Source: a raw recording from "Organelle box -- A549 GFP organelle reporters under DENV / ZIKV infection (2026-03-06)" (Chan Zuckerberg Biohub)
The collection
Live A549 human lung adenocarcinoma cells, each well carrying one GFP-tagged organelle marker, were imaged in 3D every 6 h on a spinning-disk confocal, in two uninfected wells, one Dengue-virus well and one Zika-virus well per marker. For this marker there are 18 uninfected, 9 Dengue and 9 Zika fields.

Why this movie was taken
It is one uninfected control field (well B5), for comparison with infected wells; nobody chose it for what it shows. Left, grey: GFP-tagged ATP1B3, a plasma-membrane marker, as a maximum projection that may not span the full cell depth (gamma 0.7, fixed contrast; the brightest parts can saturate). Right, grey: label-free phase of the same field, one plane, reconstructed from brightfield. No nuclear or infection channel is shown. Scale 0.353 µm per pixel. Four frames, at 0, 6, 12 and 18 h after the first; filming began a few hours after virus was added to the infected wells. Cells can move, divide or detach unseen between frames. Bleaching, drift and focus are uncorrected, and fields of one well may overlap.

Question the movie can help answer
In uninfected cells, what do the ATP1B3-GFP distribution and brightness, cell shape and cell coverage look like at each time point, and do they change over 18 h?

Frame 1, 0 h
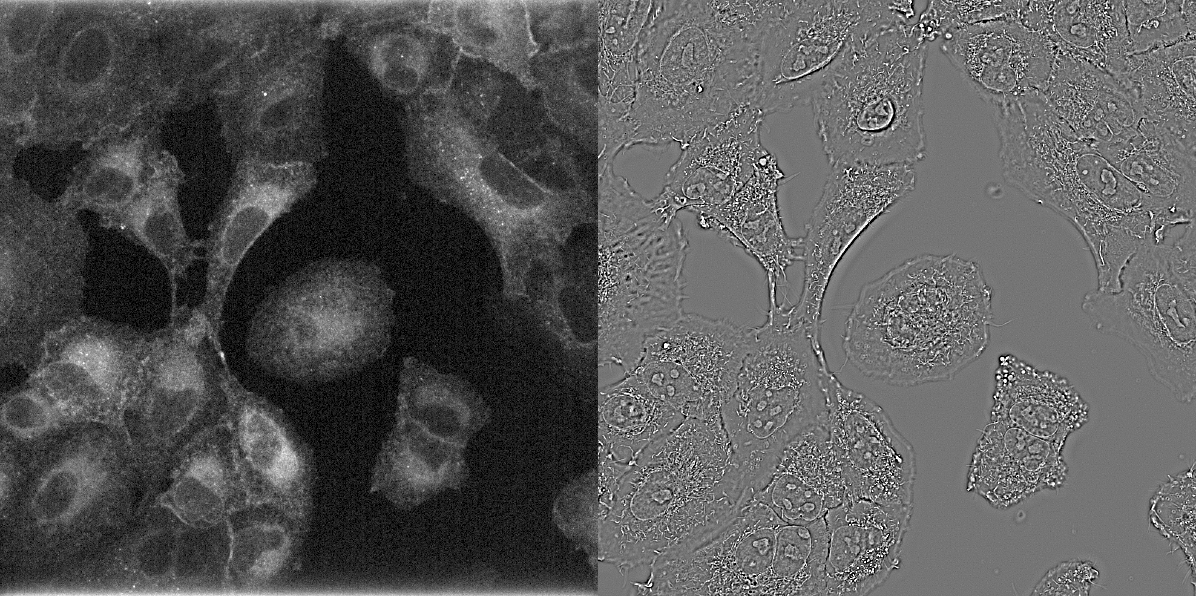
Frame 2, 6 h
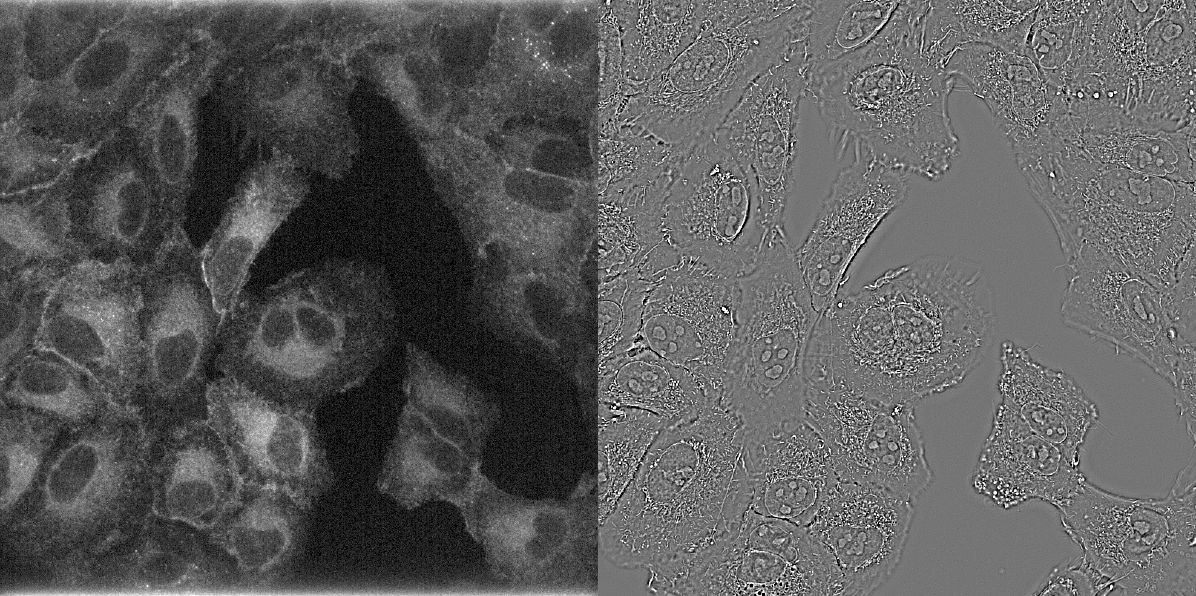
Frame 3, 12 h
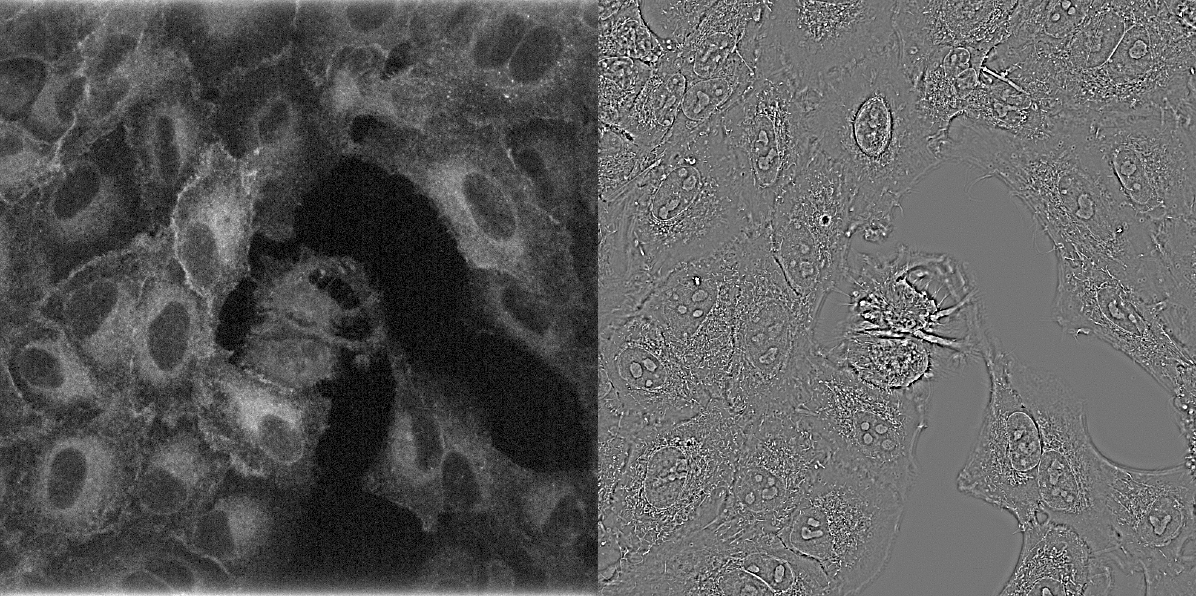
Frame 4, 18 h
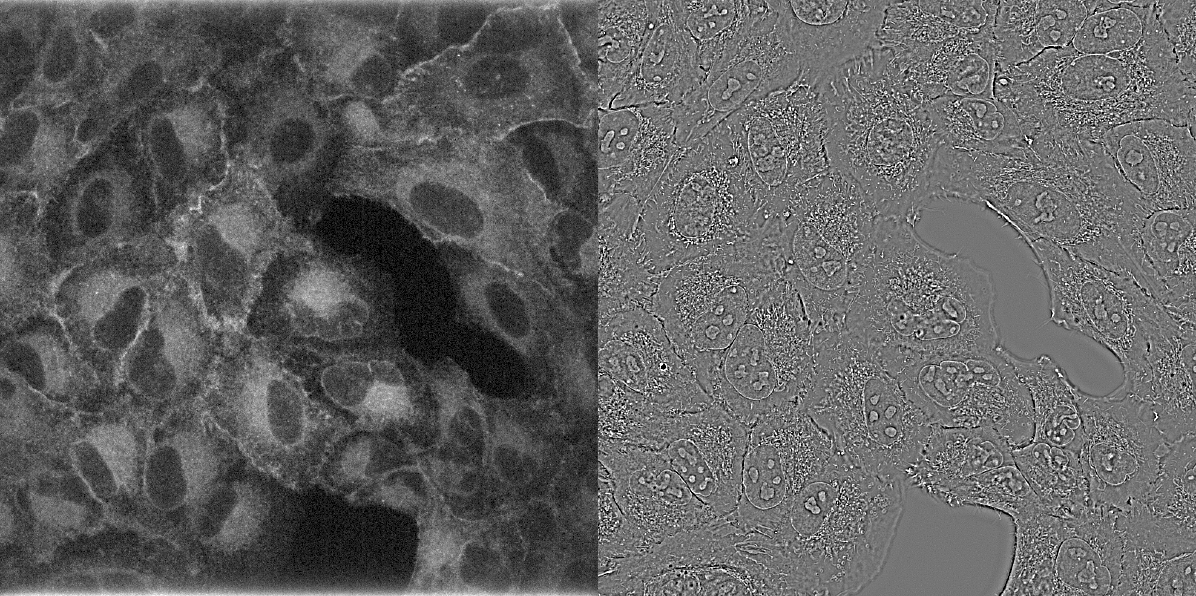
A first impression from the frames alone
A binucleate cell apparently divides into two cells with lobed or multi-compartment nuclei. Frames: two similar nuclei lie in one cell at 6 h. Two compact bodies separated by a cleft lie there at 12 h, and two respread cells at 18 h. The upper cell has a lobed nucleus crossed by thin marker lines, and the lower has two unequal marker-rimmed compartments. Known: binucleate cells can divide with extra chromosomes and centrosomes and missegregate. Inference: two-way cytokinesis went ahead, but chromatin was packaged abnormally. This would be spontaneous nuclear instability in an uninfected control, so similar nuclei in infected wells should not be blamed on virus without counting. Mitosis was not caught, and the lower cell's descent is inferred from position.

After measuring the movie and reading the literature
Two-nucleus cell probably divides into lobed-nucleus daughters
In one untreated lung-cancer culture, one cell with two nuclei probably divided into two cells that both have a large, notched nucleus, but no chromosomes were imaged and recently divided neighbours also show milder folds, so faulty chromosome packaging is untested.

What cannot be tested comes first. There is no DNA, spindle or centrosome label and frames are 6 h apart, so division, lineage, ploidy and chromatin packaging are all inferred, from one event.

What is seen matches the first reader. At 6 h a large cell at a gap edge holds two smooth nuclei (130 and 134 µm²; solidity 0.96). At 12 h the same place holds two compact bodies separated by a cleft with fibres. At 18 h two spread cells stand there, 2 of 2 with a notched large nucleus (262 and 293 µm²; solidity 0.75 and 0.85, against 0.96-0.97 in five neighbours). In phase the lower nucleus looks like one lobed outline, so its 'two compartments' are better read as lobes.

Division is the best reading, about 75%. Two neighbours at lower right plausibly became four small cells, so they are unlikely to be the source of the lower cell. Those inferred ordinary daughters have nuclei of 72-127 µm², smaller than the two lobed ones by two to four times. Against this, the lobed nuclei lie inside the size range of interphase neighbours (184-323 µm²), so size does not show ploidy. At 12 h neither body has a dark nuclear disc at its centre (1.34 and 1.17, against 0.52-0.58), but the same cell shows no clear disc at 0 h either, and a second test at 12 h gave values as low as a nucleus gives (0.30, 0.49; 0.48 at 6 h). I therefore count the missing disc as weak.

The claim of abnormal packaging is weaker still. At least 1 of 4 ordinary daughters has a sharp fold. A maximum projection can lay membrane or bright perinuclear material over a nucleus, producing GFP lines and hiding the rim; the main concavities lie exactly there. The notches on the free rims are also visible in phase, a separate single plane, so projection alone does not produce them. Scaling, saturation, shift and repeated frames do not explain the sequence.

No other movie of five repeats it; 0 of 2 binucleate-looking cells followed there divided within 6 h. The advice to count lobed nuclei in controls before blaming a virus is sound, but no rate was measured.

No paper accompanies the record. The nearest opened paper, PMC5355243, follows binucleate cells through bipolar division with FISH; others show that most induced binucleate cells divide and that nuclei stay regular after cytokinesis failure. What is left is a single untreated A549 example, a new case of a known kind.

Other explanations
1) Ordinary early-G1 folding, more visible in a large flat nucleus: at least 1 of 4 inferred ordinary daughters has a sharp fold; their solidity (0.93-0.95) is below that of interphase nuclei (0.96-0.97) but above 0.75 and 0.85. About 45% if it divided. 2) Missegregation or a multipolar-to-bipolar spindle: fits shape, no chromatin or spindle evidence; about 35% if it divided. 3) Outline effect from bright or granular material over the rim, or overlapping membrane in the projection: can explain part of the low solidity and the GFP lines, not the free-rim notches in phase; about 20% as main cause. 4) No division: the lower cell migrated in and the upper only contracted; about 20%. The lobed immigrant and the lost 12 h body it needs were not seen, but tracking is sparse. 5) Two tightly apposed cells at 6 h: one outline and shared perinuclear signal argue against; about 5%.

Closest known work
Nearest: PMC5355243 (passages read): live imaging plus FISH of binucleate HBEC and MeT5A cells; bipolar divisions of binucleates gave nondisjunction and near-tetraploid cells. Same: bipolar division of a binucleate cell. Differs: asbestos or cytochalasin, other lines, no lobed daughter nuclei in the passages read. PMC3208627 (passages read): 86-91% of cytochalasin-induced binucleate HCT116, H1299 and HeLa cells entered mitosis; p53-proficient tetraploids mostly divide bipolarly. PMC13672370 (passages read): tetraploid G1 RPE-1 nuclei deform after mitotic slippage, not after cytokinesis failure; it scores the tetraploid nucleus, and the passages read do not cover daughters of its next mitosis. PMC5438690 (passages read): binucleate cells arise from failed cytokinesis in spheroids and occur in 2D cultures. PMC8986533 (passages read): DNA damage in the first tetraploid S phase. PMC2719800 (abstract only): pole coalescence and missegregation. Left as new: only one untreated A549 example with notched nuclei in both inferred daughters.

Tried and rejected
Darkest-spot test for a nucleus at 12 h: 0.30 and 0.49 against 0.48 at 6 h; does not support absence of a nucleus, and boxes were rough. Summed cell GFP at 0 and 6 h: no usable lineage test. Infected fields viewed but not counted; indented nuclei are visible in the Dengue field at 18 h. Tracking was by eye. Not run: automatic lineage linking, systematic counts of lobed nuclei, a second rater.

